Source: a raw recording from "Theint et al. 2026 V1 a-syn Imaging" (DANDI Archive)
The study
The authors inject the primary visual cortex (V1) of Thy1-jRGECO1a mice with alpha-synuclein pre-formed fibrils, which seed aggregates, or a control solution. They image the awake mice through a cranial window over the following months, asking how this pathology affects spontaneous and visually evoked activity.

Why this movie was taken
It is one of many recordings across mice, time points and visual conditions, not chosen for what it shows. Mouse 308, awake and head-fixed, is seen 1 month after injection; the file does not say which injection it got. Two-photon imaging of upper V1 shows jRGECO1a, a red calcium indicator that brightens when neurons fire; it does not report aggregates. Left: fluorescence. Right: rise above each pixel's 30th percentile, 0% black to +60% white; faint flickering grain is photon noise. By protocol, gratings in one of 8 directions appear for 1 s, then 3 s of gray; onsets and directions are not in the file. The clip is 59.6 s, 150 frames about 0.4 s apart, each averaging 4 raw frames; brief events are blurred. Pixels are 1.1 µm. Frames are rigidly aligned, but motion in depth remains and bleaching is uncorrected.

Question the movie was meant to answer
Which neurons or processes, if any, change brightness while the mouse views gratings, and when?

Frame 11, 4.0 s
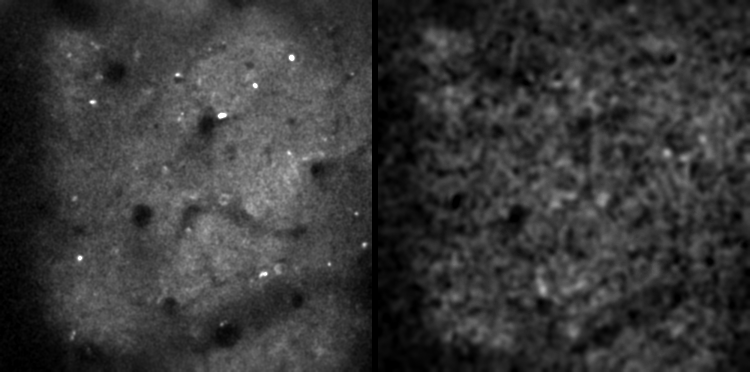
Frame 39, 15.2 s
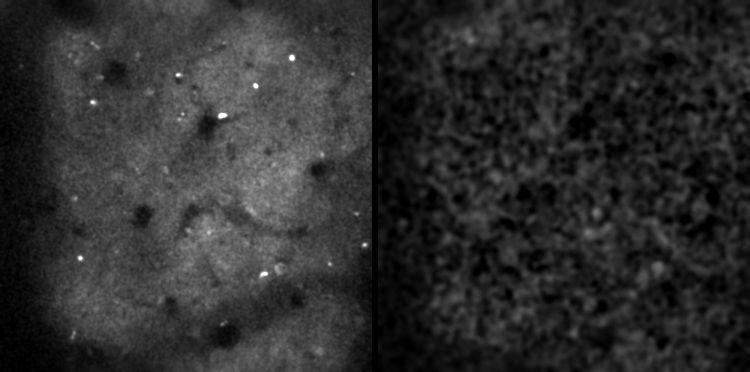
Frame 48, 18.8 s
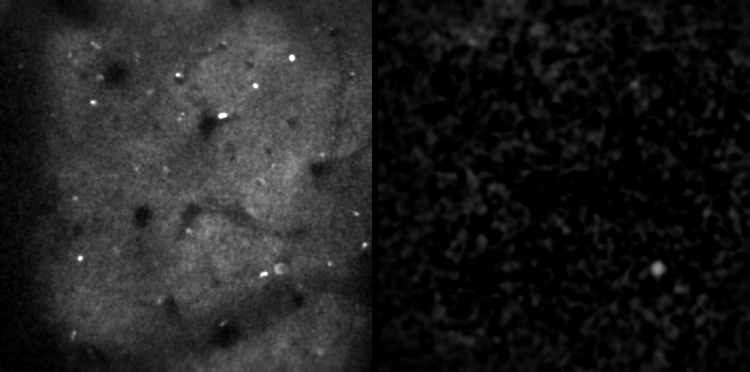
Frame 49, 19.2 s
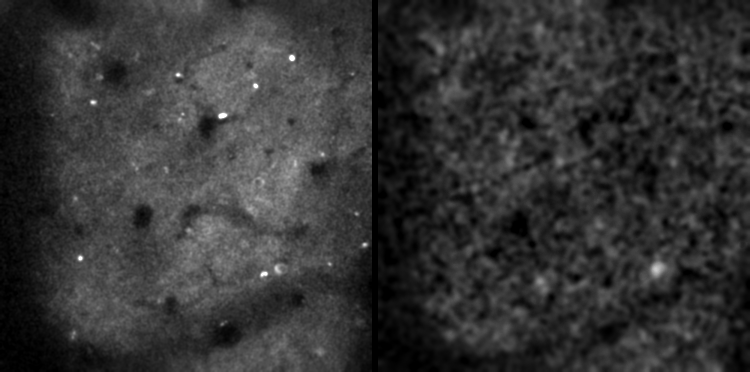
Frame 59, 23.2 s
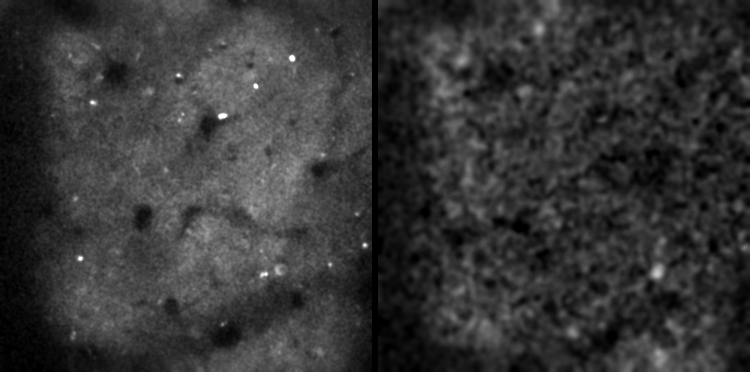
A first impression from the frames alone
A third, recurrent soma-sized patch missed in the notes. The notes treated the patch at 19.2 s as new and dropped it when it faded. In the sheets a similar patch appears at essentially the same place at 4.0, 11.6, 13.6, 19.2, 24.4 and 28.8 s. Recurrence at one place is unlikely for photon noise. At 13.6 s it stands out while the neuropil is low and the neuron beside the branching vessel is quiet. It often appears when the neuron beside the lower puncta is also raised (11.6, 13.6, 19.2 and 24.4 s), which hints at partial co-activity. It does not accompany that neuron at 6.8, 18.8 or 34.0 s. It could be a weakly active cell body or dendrite near the edge of focus, or a structure exposed by recurring depth shifts.

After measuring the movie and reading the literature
One faint "recurring cell" is two structures
A faint flickering spot in the visual cortex of one awake mouse is really two neighbouring sources about one cell-width apart, probably a weakly active nerve cell and a thin structure that brightens near a fixed point in the field's four-second rhythm.

The first reader saw a soma-sized patch return at one place six times. The flicker is real, but 4 of the 6 times belong to one source and 2 to another. This is one region in one movie.

Each frame was compared with 2,299 other positions. At 11.6, 13.6, 24.4 and 28.8 s a point P stands out (z 4.4-5.6). At 4.0 and 19.2 s P does not (z -1.3, 1.1), and the light is at Q, about 12 px (13 µm) lower (z 5.4, 3.0). A joint fit assigns these frames the same way, and the traces do not correlate (r=0.06). Drawing one region over both would mix two signals, a known problem (PMC8815790).

What P is remains inferred. Its size (9-12 px) is close to the two obvious neurons (12-13 px), and at 11.6-14.0 s the image is still and in focus. Against this, there is no clear ring, and its biggest events fall in 22-33 s, when motion and focus change; with motion and field terms removed the 28.4 s peak shrinks to +11%. Leaving that window out, P still reaches the field's top 2% in 12 of 124 frames, as do only 1.9% of positions: good, not overwhelming. Depth cannot be tested directly here.

Q is unlikely to be vessel-edge movement: vessel measures explain 5% of it. All 9 of its frames above z 3 fall in four of ten phases of a 4-s cycle, the protocol's trial length; onsets are not in the file, so the grating link is inferred. Q also follows whole-field brightness (r=0.42), so a neuropil patch remains possible. A streak to its right seemed to share its trace, but it was chosen from Q's own map; cross-validation passed in one half (0.43) and failed in the other (0.08).

The partnership with the neuron beside the lower puncta (B) is weak: r=0.24, against 0.63 with neuron A (0.23 and 0.33 outside 22-33 s). Shared arousal or stimulus drive is not excluded.

Processing: each frame averages four raw ones, which blurs brief events but cannot move a source 12 px. The right-hand dF/F panel was not used for measurement. Smoothing widens footprints (about 5.5 px blur, calculated), so a smaller dendritic profile could look soma-sized. Rigid alignment leaves depth motion. The excerpt is 600 of 1,500 raw frames, so event rates are not general.

The source preprint could not be read and the mouse's other two movies show different fields. Injection type is unknown; nothing here bears on synuclein. It corrects an annotation and is otherwise ordinary.

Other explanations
1. Photon noise: P and Q exceed same-frame nulls at several separate times; <2%.
2. P is mainly a depth-shift effect: about 15%. It may well contribute at 25-30 s; it does not explain 11.6-14.0 s, where proxies are at baseline. The decisive test, a structural channel or z-stack, does not exist in this file.
3. Q is vessel-edge movement: vessel test came out against it (R2 0.05; edge 297.04 in Q frames, 296.89 otherwise, sd 0.34); about 10%.
4. Q is a bright patch of general neuropil, or stimulus-linked tissue motion: Q correlates 0.42 with whole-field brightness, motion plus field components explain 34%, motion 24% outside 22-33 s; about 25%.
5. P and Q are compartments of one cell firing separately: r=0.06, partial -0.19; about 10%.
6. A specific P-B link: r 0.24, one minute, no arousal or stimulus record; <10%.

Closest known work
Nearest: PMC8815790 (TUnCaT, passages opened). Same: a region's trace picks up transients from a dendrite, neighbour or background whose shape does not match the cell. Differs: general method on other data. What is left as new: only this instance and the corrected times.
PMC5519560 (passages opened): grating-driven neuropil in V1 is coherent and more reliable than somata; layer 2/3, other indicators.
PMC7318612 (passages opened): axial motion of microns causes false signals in V1, some coinciding with gratings; synapses, with an anatomical channel.
PMC7092962 (passages opened): about half of superficial layer 2/3 cells respond to gratings.
PMC6181368 (passages opened): Thy1-jRGECO1a in V1, nuclear export signal, lysosomal background; anaesthetised.
PMC8643497 (passages opened): fibril-seeded mice with raised activity and synchrony; this movie's injection is unknown, so it tests nothing here.

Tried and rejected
Registration script failed on a library argument, rewritten. A 3-MAD threshold missed the visibly active neuron B (0 events), so the position null replaced it. Lag-8 trial repeats (Q 0.50, P 0.06, B 0.52, streak 0.80) were uninformative: 7 pairs, equally large values at other lags. P's 4-s modulation (0.191, block-roll p 0.027) is matched by 14% of the field, so no grating response is claimed for P. Vessel-edge account of Q tested and not supported; streak cross-validation passed in one half and failed in the other. Not possible: ring at higher resolution, z-stack, running or pupil, stimulus onsets, raw 10 Hz frames.

